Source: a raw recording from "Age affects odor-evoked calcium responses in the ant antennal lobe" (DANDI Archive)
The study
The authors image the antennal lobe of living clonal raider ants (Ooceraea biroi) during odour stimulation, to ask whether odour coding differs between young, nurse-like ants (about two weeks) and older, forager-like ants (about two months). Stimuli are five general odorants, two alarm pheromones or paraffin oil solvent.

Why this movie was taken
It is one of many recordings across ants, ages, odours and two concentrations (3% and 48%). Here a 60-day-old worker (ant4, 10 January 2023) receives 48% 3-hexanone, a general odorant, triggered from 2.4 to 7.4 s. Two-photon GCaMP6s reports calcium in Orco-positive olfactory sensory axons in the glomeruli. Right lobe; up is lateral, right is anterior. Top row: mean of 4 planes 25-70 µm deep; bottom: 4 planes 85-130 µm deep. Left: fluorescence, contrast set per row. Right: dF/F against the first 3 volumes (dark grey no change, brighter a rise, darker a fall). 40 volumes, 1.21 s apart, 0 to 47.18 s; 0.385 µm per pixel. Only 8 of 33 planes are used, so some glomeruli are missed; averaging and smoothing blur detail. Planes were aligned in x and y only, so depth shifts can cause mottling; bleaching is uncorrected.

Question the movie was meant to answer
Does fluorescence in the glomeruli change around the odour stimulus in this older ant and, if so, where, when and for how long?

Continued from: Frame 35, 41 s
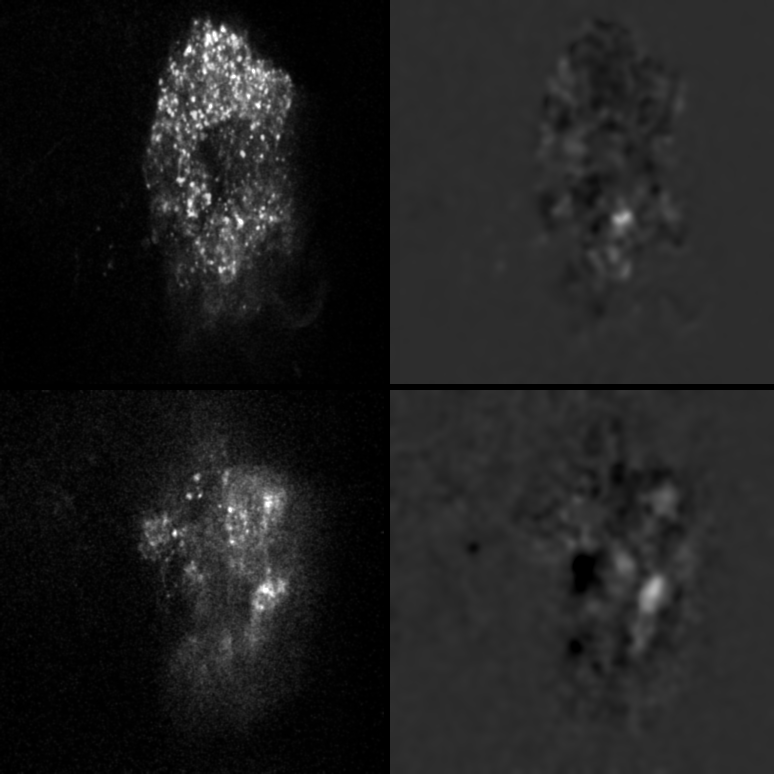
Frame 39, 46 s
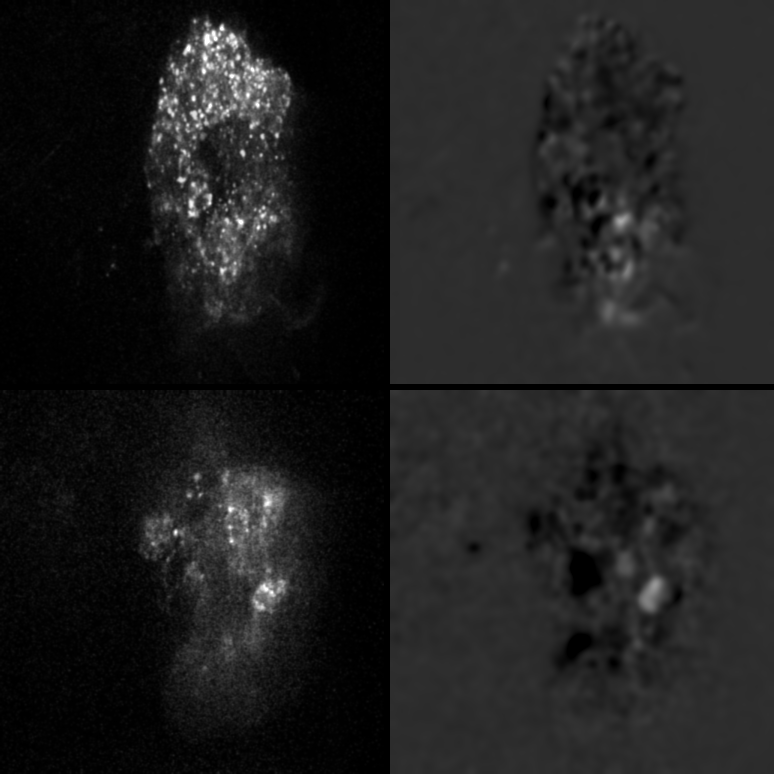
The strongest deep, anterior glomerular cluster keeps losing calcium but is still up about 34% at 46.0 s, almost 39 s after the 3-hexanone trigger ends. The slow fall fits gradual loss of residual odour or receptor firing, or slow calcium clearance, though the cluster now has a fall along its anterior edge, so displacement contributes to its apparent shape. The trailing medial spot and the more lateral cluster fade to baseline over these volumes, while the central spot stays faint. Widening posterior falls make it unsafe to call all of that loss clearance; uncorrected bleaching could add to it.

The superficial medial terminals reappear abruptly at 44.8 s, long after the odour, and fade partly by 46.0 s. At 44.8 s the lateral lobe is only mildly mottled and nearby puncta largely hold their places, so spontaneous activity cannot be excluded. This site brightened in the same way at 3.6 s, and here no odour was being delivered, which further weakens its link to 3-hexanone. By 46.0 s the surrounding puncta are rearranged, so movement shapes its fade. The compact spot further lateral persists, its origin unresolved.

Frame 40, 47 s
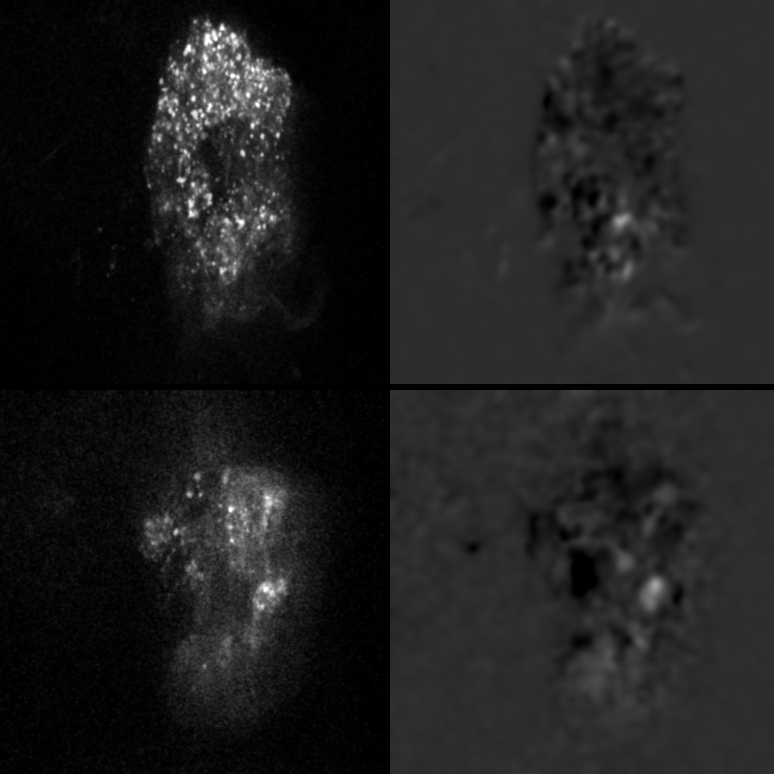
The strongest deep, anterior glomerular cluster remains raised by about 33% at 47.2 s, almost 40 s after the 3-hexanone trigger ends, roughly a third of its peak. Its return to baseline is never seen, so the recording gives only a minimum duration for the rise. Lingering odour or receptor firing and slow calcium clearance remain possible causes. The central spot stays weakly raised, and the more lateral cluster remains nearly flat.

The superficial medial terminals vanish within this one volume. At the same time, a broad, diffuse rise spreads through the medial deep lobe and the posterior-medial fall shrinks. These simultaneous changes at both depths fit tissue moving through the sampled planes, not new sensory input, although they do not settle what brightened the terminals at 44.8 s.

The most defensible response is therefore restricted, centred on the main deep, anterior cluster, and prolonged. A second 3-hexanone trial on this ant raises the same deep clusters and leaves the main one almost 50% up at the same time, whereas isopropanol gives only a weak, slow rise there. That ties the response to 3-hexanone rather than to the air pulse, though a solvent trial in this ant is still needed.

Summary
Orco-positive sensory neurons in the antenna turn odour binding into spikes, and their axons carry this input to glomeruli, where GCaMP6s reports calcium entry. In this forager-aged ant, the sampled lobe was nearly flat at 0 s. 3-Hexanone was triggered at 2.4 s. By 6 s, two deep, anterior clusters brightened, probably glomeruli or small groups of them. The more medial one dominated, peaking at about 107% near 10.9 s, with smaller rises beside it and toward the lobe's centre. After the trigger ended at 7.4 s, the weaker sites dimmed unevenly while the main cluster fell slowly, to about 62% at 35.1 s and 33% at 47.2 s. Residual odour, continued firing, slow calcium clearance and GCaMP6s decay could all prolong it. A superficial medial spot rose by 3.6 s, but it did the same with isopropanol in this ant and reappeared at 44.8 s without odour, so it is not a specific response. Movement in depth caused many of the other rises and falls.

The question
The movie answers largely yes. Fluorescence rises around the stimulus in a restricted deep, anterior group. The main cluster begins between 4.8 and 6 s, peaks near 10.9 s, halves by about 40 s and is still raised at 47.2 s, so its rise lasts at least 41 s with no full return to baseline seen. The calmer volumes at 25.4 and 42.4 s, when the main cluster was up about 80% and 43%, best support persistence without a large depth shift. The lateral cluster is flat and the central spot weak by 47.2 s. A second 3-hexanone trial on this ant, despite strong movement, raised the same deep sites with similar timing and persistence; isopropanol raised the main one by at most about 25%, slowly. Two other ants of this age also showed deep, anterior rises to 3-hexanone, and a solvent trial in a young ant showed none. Superficial responses, apparent inhibition and exact durations are unresolved. Without a solvent trial in this ant, and with eight sampled planes and no young ant given 3-hexanone here, neither full odour tuning nor an age effect can be shown.

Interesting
1. The main cluster outlasts its neighbours although all these axons carry the same indicator: about a third of its peak remains at the end, against almost none in the lateral cluster. The repeat trial shows the same ranking. In Camponotus ants, projection neurons usually return to baseline within several seconds of odour offset [PMC2841603], far sooner than these sensory axons. Its receptor may be more sensitive to residual 3-hexanone or release it slowly, or its terminals may clear a larger calcium load more slowly. Confidence is high for persistence, low for cause. Test: longer recordings, 3% odour, solvent trials and odour measurement at the antenna.

2. The deep clusters rise about 2.4 to 3.6 s after the trigger and keep growing past its end. The repeat and two other ants show a similar delay, which suggests odour delivery and gradual build-up at the antenna more than slow receptors, with indicator integration adding to the growth. Confidence is high for the delay, moderate for delivery as a cause. Test: faster imaging of these planes with simultaneous odour sensing.

3. A deep posterior fall persists and is prominent at 47.2 s, even though the superficial puncta then resemble baseline. Odour could have suppressed tonic input there, but displacement, local deformation or bleaching is likelier; the bright spot that appeared beside it also appears with isopropanol. Confidence in inhibition is low. Test: three-dimensional registration, a calcium-insensitive red reference and solvent repeats in this ant.

